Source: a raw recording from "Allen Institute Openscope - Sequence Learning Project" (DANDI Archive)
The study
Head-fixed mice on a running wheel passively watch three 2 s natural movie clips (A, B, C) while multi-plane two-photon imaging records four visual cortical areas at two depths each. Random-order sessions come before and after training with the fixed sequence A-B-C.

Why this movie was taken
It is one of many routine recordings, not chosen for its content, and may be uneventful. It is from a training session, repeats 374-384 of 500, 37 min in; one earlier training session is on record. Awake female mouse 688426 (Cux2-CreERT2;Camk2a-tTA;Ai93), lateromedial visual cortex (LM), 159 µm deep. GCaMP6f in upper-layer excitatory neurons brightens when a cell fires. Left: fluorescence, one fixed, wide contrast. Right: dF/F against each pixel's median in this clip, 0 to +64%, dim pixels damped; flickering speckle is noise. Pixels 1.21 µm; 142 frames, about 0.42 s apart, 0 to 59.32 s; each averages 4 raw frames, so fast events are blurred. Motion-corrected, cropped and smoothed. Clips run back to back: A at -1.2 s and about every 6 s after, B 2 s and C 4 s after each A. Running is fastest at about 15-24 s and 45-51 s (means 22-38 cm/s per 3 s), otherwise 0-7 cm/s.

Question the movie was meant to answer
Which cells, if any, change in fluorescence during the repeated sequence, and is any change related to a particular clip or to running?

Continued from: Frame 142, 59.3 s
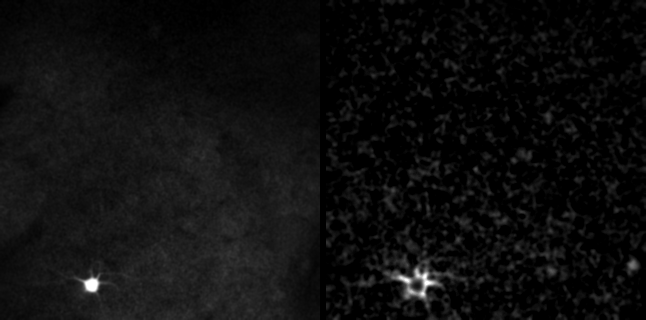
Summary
Upper-layer excitatory neurons of LM fire sparsely here, mostly in brief turns; spiking loads them with calcium, which GCaMP6f reports until pumps and exchangers clear it. The most active cell, permanently bright, bursts repeatedly, its radial dendrites lighting up nearly together, probably through back-propagating spikes. Eleven onsets appear, at about 0.8-1.3, 9.3, 12.2-12.6, 24.4-24.8, 28.6 (weak), 30.7, 42.9, 49.2-49.6, 53.9, 56.8 and 58.9 s. Most bursts lose their distal dendritic signal within about a second, leaving a proximal remnant (13.5, 50.5 s) and then near-rest (33.2 s). The soma clears far more slowly: during the silence around the first fast run (about 15-24 s) it dims steadily by about 40%. The cell bursts in the second run.

Other neurons contribute scattered transients. Several rise together at 21.0 s, 0.2 s into C, with a 9% neuropil rise, and fade by 21.5 s; the background texture does not change, which favours a brief shared volley over movement in depth. A companion, strongly active from 49.6 s, keeps gaining signal to 50.5 s, clears slowly, and brightens again at 55.5-56.4 s. Two mid-field cells rise early in C (51.3-51.7 s).

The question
Partly answered. The permanently bright neuron changes most clearly: six of eleven onsets fall within 0.75 s of the A-to-B transition, including five of the six largest. However, it skips cycles and also fires early in C (9.3 s), late in C (28.6 s), in mid-A (53.9 s), at B-to-C (56.8 s) and at C-to-A (58.9 s). Randomly timed onsets would crowd that closely around some point of the cycle about one time in four. In a later training recording of this animal, what appears to be the same cell bursts in A, B and C, and in a random-order recording also during grey screen, so much of its firing is probably spontaneous. The companion's two strong responses occur during B, but it also rises in A (47.5 s). One mid-field cell fires in C (27.8, 39.1, 51.3 s) but also in A (36.6, 47.1 s); both links are tentative. Running is neither necessary (30.7, 42.9 s) nor clearly suppressive (49.6 s) for the bright neuron. The two largest neuropil rises (21.0, 51.3 s) come early in C during or just as a run ends, a possible joint effect of clip and running seen only twice. Ten cycles and two runs are too few to separate preference from chance.

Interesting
First, the permanently bright neuron has a filled soma without a dark nucleus even when dimmest and unsaturated, unlike the ring-shaped cells, yet it fires. Its dendrites clear in about a second but its soma over many. Nuclear filling is a known correlate of GCaMP-related ill health, and weaker buffering may explain faster signals in low-expressing lines (PMC4177405), so overexpression with heavy buffering is likely, though unproven. High-resolution stacks, nuclear-to-cytoplasmic ratios and imaging across days would test this.

Second, its bursts cluster near the A-to-B change but fail often. This could reflect late A features, the scene change, learned anticipation or chance. Confidence is low, since I chose the time window after seeing the bursts and a later session does not repeat the pattern. All 500 repeats, compared with the random-order sessions and with B omitted, would separate these.

Third, the companion's first strong response keeps growing for about a second while the other neuron clears, suggesting sustained spiking. Onsets near each other hint at shared drive, but the cells also fire apart. Confidence is low. Volumetric imaging would control for depth, and whole-session correlations or paired recordings would test shared input.

